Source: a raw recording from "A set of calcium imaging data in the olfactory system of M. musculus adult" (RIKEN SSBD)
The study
The authors use in vivo two-photon GCaMP imaging in adult mice at several levels of the olfactory system (sensory neurons, their axon terminals, mitral/tufted cells) to compare activity during nasal airflow and during odors at several dilutions.

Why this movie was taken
It is one recording of that collection: mitral/tufted cells expressing GCaMP3 (probably dendrites in glomeruli, inferred) in the olfactory bulb of a tracheotomized mouse with artificial sniffing, one cycle per 0.6 s (inferred). Odor: butyric acid 1:100 (inferred from the label) for 12 s; onset about 55 s, inferred, not recorded. Both panels show the same 334 x 24 µm strip, 0.66 µm per displayed pixel. Top: fluorescence (gray). Bottom: dF/F against the mean of 48-53 s, blurred 4 µm: black no change, red +30%, yellow +80%, white +150% or more, blue -25%, cyan -50%. Frames are 0.099 s apart, each the mean of 3 scans, covering 48.0-75.8 s of an 81 s recording. No motion or bleaching correction, so drift or focus shifts can mimic signal changes. No clock or odor marker is stated.

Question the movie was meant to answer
Does fluorescence in this strip change around the odor period, and if so where, when, in which direction, and with any relation to the sniff cycle?

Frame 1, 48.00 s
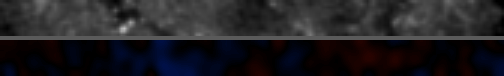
The strip probably crosses several olfactory glomeruli, where mitral and tufted cells spread their apical dendritic tufts. Each glomerulus collects axons from sensory neurons expressing one receptor type. Their glutamate depolarizes the tufts, and calcium enters through synaptic and voltage-gated channels, brightening GCaMP3. Periglomerular and other inhibitory interneurons hold this drive in check, so an odor can excite some glomeruli and suppress others. Each artificial sniff also renews the air over the nasal epithelium, and in other work airflow alone activates some sensory neurons, so these cells may already be paced every 0.6 s. Butyric acid, expected near 55 s, will test what odor adds to or takes from that ongoing activity.

For now the cells are in their pre-odor state. GCaMP3 shows a dim, mottled neuropil, as expected of interwoven dendrites at modest resting calcium, broken by darker gaps that may be vessels or spaces between glomeruli. One small bright spot beside such a gap could be a cell body or thick process. The dF/F is patchy and weak: one stretch of neuropil lies modestly below its own mean, another slightly above. Because this frame belongs to the baseline window, these patches could reflect sniff phase, spontaneous activity, noise or slight movement; one frame cannot separate them.

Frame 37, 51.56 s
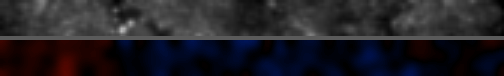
The mitral and tufted dendrites are still in their pre-odor state, with no sustained change, but airflow already seems to pace them. GCaMP3 in the far-end tufts (the end away from the bright spot) rises and falls about every 0.6 s, by roughly 9% from trough to peak. The middle neuropil nearer the spot follows with about 7% and the opposite-end tufts with about 4-5%, on top of slower wandering. The bright spot does not pulse, so whole-field motion or a brightness change is an unlikely cause. In other work most tufted cells and a minority of mitral cells in anesthetized mice lock to the sniff without added odor [PMC7378796].

The patch across the dark gap mainly drifts over seconds and hardly follows the rhythm. The opposite-end tufts have just risen to about 8% and are falling back, while much of the rest is slightly below its mean; about a second earlier the far end was raised instead. Such patches roughly fill a stretch of neuropil ending at a dark gap, which would fit drive shared by the tufts of one glomerulus. Drive that varies from sniff to sniff or spontaneous input probably supplies the slower part. Any odor response must outlast or exceed this paced flicker.

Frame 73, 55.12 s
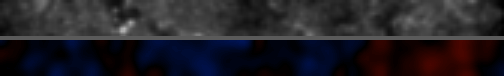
The mitral and tufted dendrites show no clear odor response yet, although the time has reached the inferred onset of butyric acid. GCaMP3 is modestly raised, by about 5%, in the neuropil at the strip end far from the bright spot, while much of the middle is slightly below its mean and the earlier rise beside the spot has gone.

This far-end rise is probably one more airflow-paced pulse. The same tufts peaked near 53.2, 53.8 and 54.4 s at 2-9%, fell below their mean each time, and are now on the pulse due about 0.6 s after the last. Their size varies from sniff to sniff, so an early odor effect is possible only if this rise persists or grows. The patch across the dark gap instead wandered slowly, from about 9% above its mean near 52 s to 8% below it near 53 s, so its tufts seem less tied to the sniff. The raised area now reaches slightly across that gap, which weakens the single-glomerulus reading and leaves shared input or a small focus shift open.

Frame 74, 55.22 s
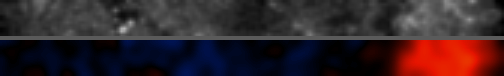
The mitral and tufted dendrites at the far end have abruptly and jointly loaded with calcium, the first change well beyond the resting flicker. Within one 0.1 s frame, GCaMP3 there climbs from slightly raised to roughly 30-40% above its baseline mean, across about 60 µm of neuropil that stops near the dark gap. The rest of the strip, including the bright spot, barely changes and its texture stays in place, so a whole-field focus shift is unlikely.

That width fits one mouse glomerulus, so the single-glomerulus reading I weakened in the last note now looks better. Sensory axons sharing one receptor probably fired together, and their glutamate, reinforced by excitation among the tufts, depolarized the dendrites and let calcium in. The timing suits the first sniff carrying butyric acid, but odor onset is inferred, and a strong airflow-driven or spontaneous burst remains possible until the rise persists or recurs with later sniffs.

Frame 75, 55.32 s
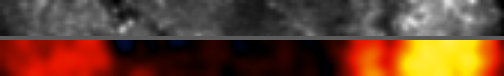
The response has spread from one glomerulus-sized territory to at least two widely separated ones, as expected if several receptor types are driven by the same sniff. In 0.1 s, GCaMP3 in the far-end tufts nearly triples its rise, from about 30% to 85%. The narrower neuropil across the dark gap jumps from near baseline to roughly 40%, and the tufts at the opposite end, beyond the bright spot, reach about 25-30%. The middle stretch and the bright spot stay near baseline, so focus drift remains unlikely.

The far-end tufts lead the others by about one frame. Their sensory neurons may bind the odor more strongly and reach threshold sooner, though a larger signal would also cross the noise earlier. In other work odor onset latencies in mouse glomerular-layer cells spread over about 150 ms and depend mainly on the glomerulus [PMC6397951]. The patch across the gap could be another glomerulus or part of the same one, divided by a vessel. The quiet middle is probably weakly tuned or held down by inhibition. This broad recruitment favors odor, but later sniffs must still exclude an airflow burst.

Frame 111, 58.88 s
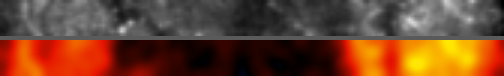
The active tufts have shifted from a fused onset burst to a train of volleys, one per sniff. GCaMP3 in the far-end tufts reached about 145-150%, the top of the dF/F scale, within 0.5 s. It then pulsed about every 0.6 s, with peaks falling from at least 150% to about 107% and troughs from about 120% to 56%. The patch across the gap peaked near 136% and now swings between about 53% and 100%. The opposite-end tufts reached nearly 100% on the second sniff and then swing between about 40% and 80-85%, in step with a curved process at their outer margin. Volleys recurring over six sniffs need renewed input, which makes odor much likelier than a single burst.

The far-end volleys peak about 0.1 s before the others and about 0.15 s earlier in the cycle than that glomerulus's weak pre-odor pulses, so odor both strengthens the activity and advances its phase. The decline probably combines sensory neuron adaptation with GABAergic feedback; the opposite end's peaks have sagged far less. The middle, which I called quiet, also pulses: to 15-20% nearer the spot on each sniff, and to about 24% farther away but only around 56.3 s, then below 10%. Weak excitation could cause this, and scattered light from bright neighbours may add to it.

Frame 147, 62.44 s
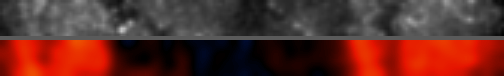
The glomeruli keep answering every sniff while their volleys shrink at different rates, with odor presumably still flowing. GCaMP3 in the far-end tufts peaks at about 102% near 59.1 s, drops to about 80% within two sniffs and then holds, with troughs sinking from about 52% to 32%. The patch across the gap declines steadily, from peaks of about 88% to 62%. The opposite-end tufts ease only from about 80% to 73%, with troughs staying between 31% and 39%, so the three territories now reach more similar peaks. The present frame catches all of them near the bottom of a cycle, around 32%.

Because one territory changes little and the texture stays in place, bleaching or focus drift is an unlikely cause of the losses. Sensory neuron adaptation is a likely contributor: calcium feedback desensitizes transduction, and in mice habituation to a 30 s odor was traced mainly to the periphery [PMC4585128]. That habituation was similar in strong and weak glomeruli, so the uneven losses here may also need differences in inhibition or receptor kinetics.

The middle neuropil nearer the spot still pulses, from peaks of about 15% to 10%, and touches baseline only in the troughs, so lateral suppression is unproven.

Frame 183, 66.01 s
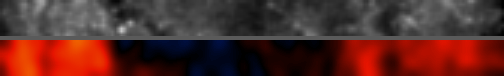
The glomeruli are settling into a slowly weakening, sniff-paced response, although odor should still be present for about another second. GCaMP3 in the far-end tufts still surges from troughs of 21-29% to peaks that ease from about 71% to 62% over six sniffs. The patch across the gap falls from peaks of about 57% to 45%, and the opposite-end tufts hold peaks of about 65-70% over troughs near 30%. The far end, strongest at onset, now peaks no higher than the opposite end. Its lower level in the present frame, about 22% against 36%, mostly reflects its earlier phase: it has nearly emptied while the other is still draining.

The patch has lost the largest share of its early peak, to about a third, against somewhat under half for the far end and two-thirds for the opposite end. Loss therefore does not simply follow initial strength, and each glomerulus probably has its own mix of receptor adaptation and GABAergic feedback.

The middle neuropil nearer the bright spot rises 5-8% on each sniff and dips to only 1-3% below baseline between them. Weak excitation is clearer here than inhibition, which could at most deepen the troughs.

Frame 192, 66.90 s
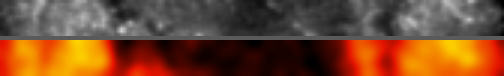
The mitral and tufted dendrites continue to be driven sniff by sniff, with calcium surging and draining twice at the expected 0.6 s spacing. GCaMP3 in the far-end tufts jumps from about 21% to 60%, falls back within about 0.4 s, then repeats. The opposite-end tufts swing between about 26% and 65%, peaking 0.1-0.2 s later. Odor-laden air probably activates the sensory neurons in brief volleys, with calcium clearance and inhibition between them.

The far-end lead repeats that of onset and has averaged 0.10 s across the odor period, so it is a stable property of the response to this odor. Before odor the two ends pulsed together, within about 0.02 s, which makes a fixed delay of airflow to one part of the nose less likely than receptor affinity or transduction speed. The patch across the gap follows the later rhythm, swinging between about 17% and 42%, favoring a separate glomerulus. These differing delays argue against movement as the cause.

The middle neuropil nearer the spot swings from about 2% below to 8% above baseline, so any inhibition there would act between volleys, and bleaching is unlikely.

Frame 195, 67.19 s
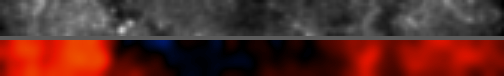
The glomeruli are draining their calcium after a sniff-driven volley, each on its own schedule. GCaMP3 in the far-end tufts falls from the first frame, from about 70% to 20-25% above baseline in 0.3 s. The opposite-end tufts hold near 70% for one more frame, then drop to about 40-45%, and the patch across the gap also holds briefly before falling to about 30%. The staggered order supports the latency differences I described.

Losing two-thirds of the far-end signal so quickly is near the limit expected for GCaMP3, so drive there probably stops almost completely, perhaps helped by GABAergic feedback. The opposite-end glomerulus either receives longer input or clears calcium more slowly.

The middle neuropil nearer the bright spot slips from slightly above to about 5% below baseline as its neighbours dim; fading scattered light or delayed inhibition could contribute. Odor should end about now, but this fall looks like an ordinary trough until the next sniff tests it.

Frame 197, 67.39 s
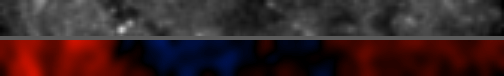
The glomeruli keep losing calcium and now sink below the troughs of the preceding sniffs, because the far end has missed a volley. In 0.2 s, GCaMP3 in the far-end tufts falls from about 21% to 7% above baseline, the patch across the gap from about 23% to 9%, and the opposite-end tufts from about 39% to 17%, below the 26-30% of their recent troughs. The last two far-end volleys began near 66.1 and 66.7 s and peaked near 66.2 and 66.8 s, so the next should be at its peak now; instead calcium only drains. My ordinary-trough reading therefore fails, and the missing volley fits odor leaving the nose near its inferred offset. The other territories, which follow later, are not yet due to peak.

The opposite-end tufts lose more than half their signal in this interval, not much slower than the far end, so their earlier lag more likely came from later input than from slow calcium clearance.

The middle neuropil nearer the spot slips from about 1% to 4% below baseline. Fading scattered light cannot by itself push it below baseline; residual inhibition or reduced airflow-driven activity could.

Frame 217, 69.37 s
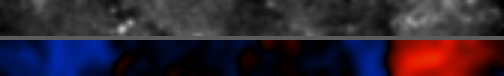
The sustained odor response has collapsed, and the glomeruli now diverge. The opposite-end tufts and the patch across the gap drop from 10-25% above baseline to roughly 10-15% below by 69.4 s. The far-end tufts dip about 6% below baseline and then pulse again every 0.6 s, from about 16% to 19% to 24% on average, nearly emptying between pulses. These pulses peak about 0.1 s later in the sniff cycle than the odor volleys did, close to the phase of the pre-odor pulses. That supports odor ending near the inferred offset, with airflow again pacing one glomerulus, now more strongly than before odor.

The growing pulses could reflect sensory neurons recovering from desensitization, release from inhibition, or a little residual odor arriving with a longer latency. The undershoot could be lingering inhibition or lost airflow drive. It develops within about 2 s of the collapse, faster than steady bleaching would produce. The sharp border between the pulsing far end and the suppressed patch strengthens the separate-glomerulus reading.

The curved process at the opposite end's outer margin stays above baseline about 0.7 s longer than the tufts beside it. During odor it drained nearly as fast as they did between sniffs, so continued activity is likelier than slow clearance. The middle neuropil nearer the spot stays about 2-7% below baseline, still pulsing weakly.

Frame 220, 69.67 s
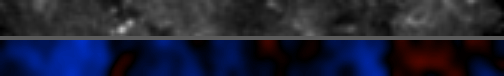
The far-end glomerulus is draining calcium after its latest sniff volley, while the other two stay suppressed and miss this cycle. GCaMP3 in the far-end tufts steps down in every frame, from about 35% to 5-8% above baseline in 0.3 s. Each step removes a similar share or more of what remains, so input has probably stopped and calcium is simply being cleared and released from the sensor. The core keeps signal longest while parts of the margin reach baseline, probably because the core started higher.

The opposite-end tufts and the patch across the gap hold about 10-15% below baseline throughout. During odor they followed the far end by about 0.1 s, so a delayed volley should have appeared here; airflow now seems to drive them too weakly, or inhibition masks it. Because the patch does not rebound as its neighbour falls, any inhibition must outlast a single volley; depressed input fits equally well. The middle slips about 5-10% below baseline, within its usual trough range.

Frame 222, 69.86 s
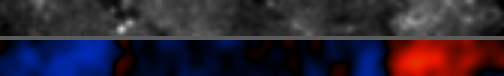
The far-end glomerulus has received its next sniff volley, close to 0.6 s after the last, so airflow still appears to pace it more than two seconds after the inferred odor offset. GCaMP3 in these tufts turns upward in the core, from about 5-8% to 10-15% above baseline while the margin stays near zero. Within another 0.1 s the core reaches about 35-40% and most of the territory 20-30%. The tufts share a fast common drive; the core's small head start may mean denser active dendrites rather than earlier input.

This rise already matches the last pulse and may not have peaked, which fits continued recovery of the sensory neurons or release from inhibition.

The patch across the gap and the opposite-end tufts remain about 10-15% below baseline. Given their usual 0.1 s lag, the next frame is the fair test of whether they miss this volley too. The middle neuropil eases toward baseline, within its flicker.

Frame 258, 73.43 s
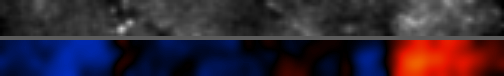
The far-end glomerulus is strengthening its airflow-paced response almost six seconds after the inferred odor offset. GCaMP3 averaged over its tufts peaks on every sniff, climbing from about 34% near 70.0 s to 43%, 48% and then about 56% from 71.7 to 72.9 s. Troughs rise from about 10% to 20%, and core and margin rise and fall together. The present frame, at about 30%, is on the upstroke of the next volley, so its lower level is sniff phase rather than decline.

Recovery from desensitization alone should only restore pre-odor activity, but these pulses are about four times larger than the 9% swings before odor. They still peak near the pre-odor phase, about 0.1 s later than the odor volleys. That fits raised sensitivity to airflow or release from inhibition; residual butyric acid remains possible because a weaker odor would probably act later in the sniff. The same build-up follows odor in three other trials of this field, so it is a reproducible after-response.

The opposite-end tufts stay about 13-16% below baseline and the patch about 7-12% below. The opposite end, which swung about 5% with each sniff before odor, now barely pulses. Its resting airflow-paced activity has probably been silenced, by inhibition or lost drive. The middle still pulses weakly with the sniff.

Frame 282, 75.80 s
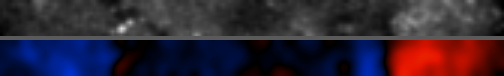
The far-end glomerulus still follows every sniff more than eight seconds after the inferred odor offset, but the volleys are beginning to shrink. GCaMP3 averaged over its tufts peaks at about 48-49% on three sniffs and 42% on the last full one, below the 56% of two seconds earlier. Troughs ease from about 16% to 12%, and the last frame catches the next rise at about 24%. The troughs remain above the pre-odor mean and above the 4% seen around 69.7 s. Raised airflow drive, lasting disinhibition or residual odor could explain this, with calcium summing between volleys.

The opposite-end tufts and the patch stay about 8-15% below baseline, without recovering or sinking further, and with almost no sniff rhythm. A level that dropped within about 2 s and then held flat does not look like bleaching. Dips of similar size follow odor in three other trials of the same field, while the pre-odor brightness is not lost from trial to trial. Prolonged suppression or lost drive of these glomeruli is therefore likelier.

The curved process at the opposite end's outer margin has joined the dip at about 10% below baseline, so its lingering signal after odor was temporary. A separate slim strip beside the bright spot stays 1-4% above baseline; it could be weak activity or a slight displacement, since the tissue has slid about half a micrometre along the strip.

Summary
Each olfactory glomerulus pools sensory axons that share one receptor. Their glutamate drives mitral and tufted dendrites, whose calcium GCaMP3 reports, while local inhibitory cells limit the response. From 48 to 55.1 s these dendrites showed only weak activity, partly paced every 0.6 s (about 9% swings at the far end, the end away from the bright spot). At 55.2 s, near the inferred odor onset, the far-end tufts loaded with calcium. The patch across the gap and the opposite-end tufts followed about 0.1 s later, and the far end reached about 150%, the top of the scale, within 0.5-0.9 s. For the next 11 s all three territories surged and drained with every sniff while their peaks shrank: by 66.9 s to about 60% at the far end, 42% in the patch and 65% at the opposite end. The volley due at about 67.4 s was missing at the far end and the response collapsed. The opposite end and the patch sank 10-15% below baseline and were still near there at 75.8 s, while the far end resumed pulses that grew to about 56% by 72 s and then eased.

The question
The movie answers this largely. Fluorescence rises at both ends of the strip and in the patch, and weakly in the middle, starting at 55.22-55.32 s and lasting about 12 s. That duration matches the odor, although its timing is inferred and there is no air-only trial. After about 67.4 s the direction splits: the far end pulses above baseline, while the other two territories stay below it. A 0.6 s rhythm is present before, during and after odor at the far end; the other two territories pulse strongly only during odor. With odor the far-end volleys peak about 0.15 s earlier in the cycle than before it, and afterwards they return close to the earlier phase. This supports sniff locking and an odor-driven phase shift, but no sniff record confirms it. Drift along the strip is only about 0.5 µm. The lasting dips repeat after odor in three other trials of the same field without the pre-odor brightness being lost from trial to trial, so bleaching is unlikely.

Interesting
1. The far-end glomerulus keeps pulsing more than eight seconds after inferred offset, about four times more strongly than before odor, while the patch beside it stays below baseline. The divergence repeats in three other trials. The pulses keep nearly the pre-odor phase, which favors raised airflow drive or disinhibition over odor acting as before, but dilute residual odor is not excluded. Recording longer, with blank-air trials, a measured odor trace and axon-terminal imaging, would help.

2. The far-end tufts lead the others by about 0.10 s throughout the odor in four trials, but by only about 0.02 s before it. The lag is therefore tied to the odor, perhaps through receptor affinity or transduction speed, rather than a fixed airflow delay. In other work odor latencies differ between glomeruli over a similar range [PMC6397951]. Faster scanning across several concentrations would test it.

3. The three glomeruli lose different shares of their early peak: the patch falls to about a third, the far end to no less than 40%, the opposite end to two-thirds. Loss does not simply follow initial strength. Peripheral adaptation is a likely cause, since habituation to a longer odor in mice was mainly peripheral, though uniform across glomeruli [PMC4585128]; inhibition may add the differences. The far-end peak is clipped by the display and the indicator may saturate. Dilution series, terminal imaging and local GABA receptor block would separate these.

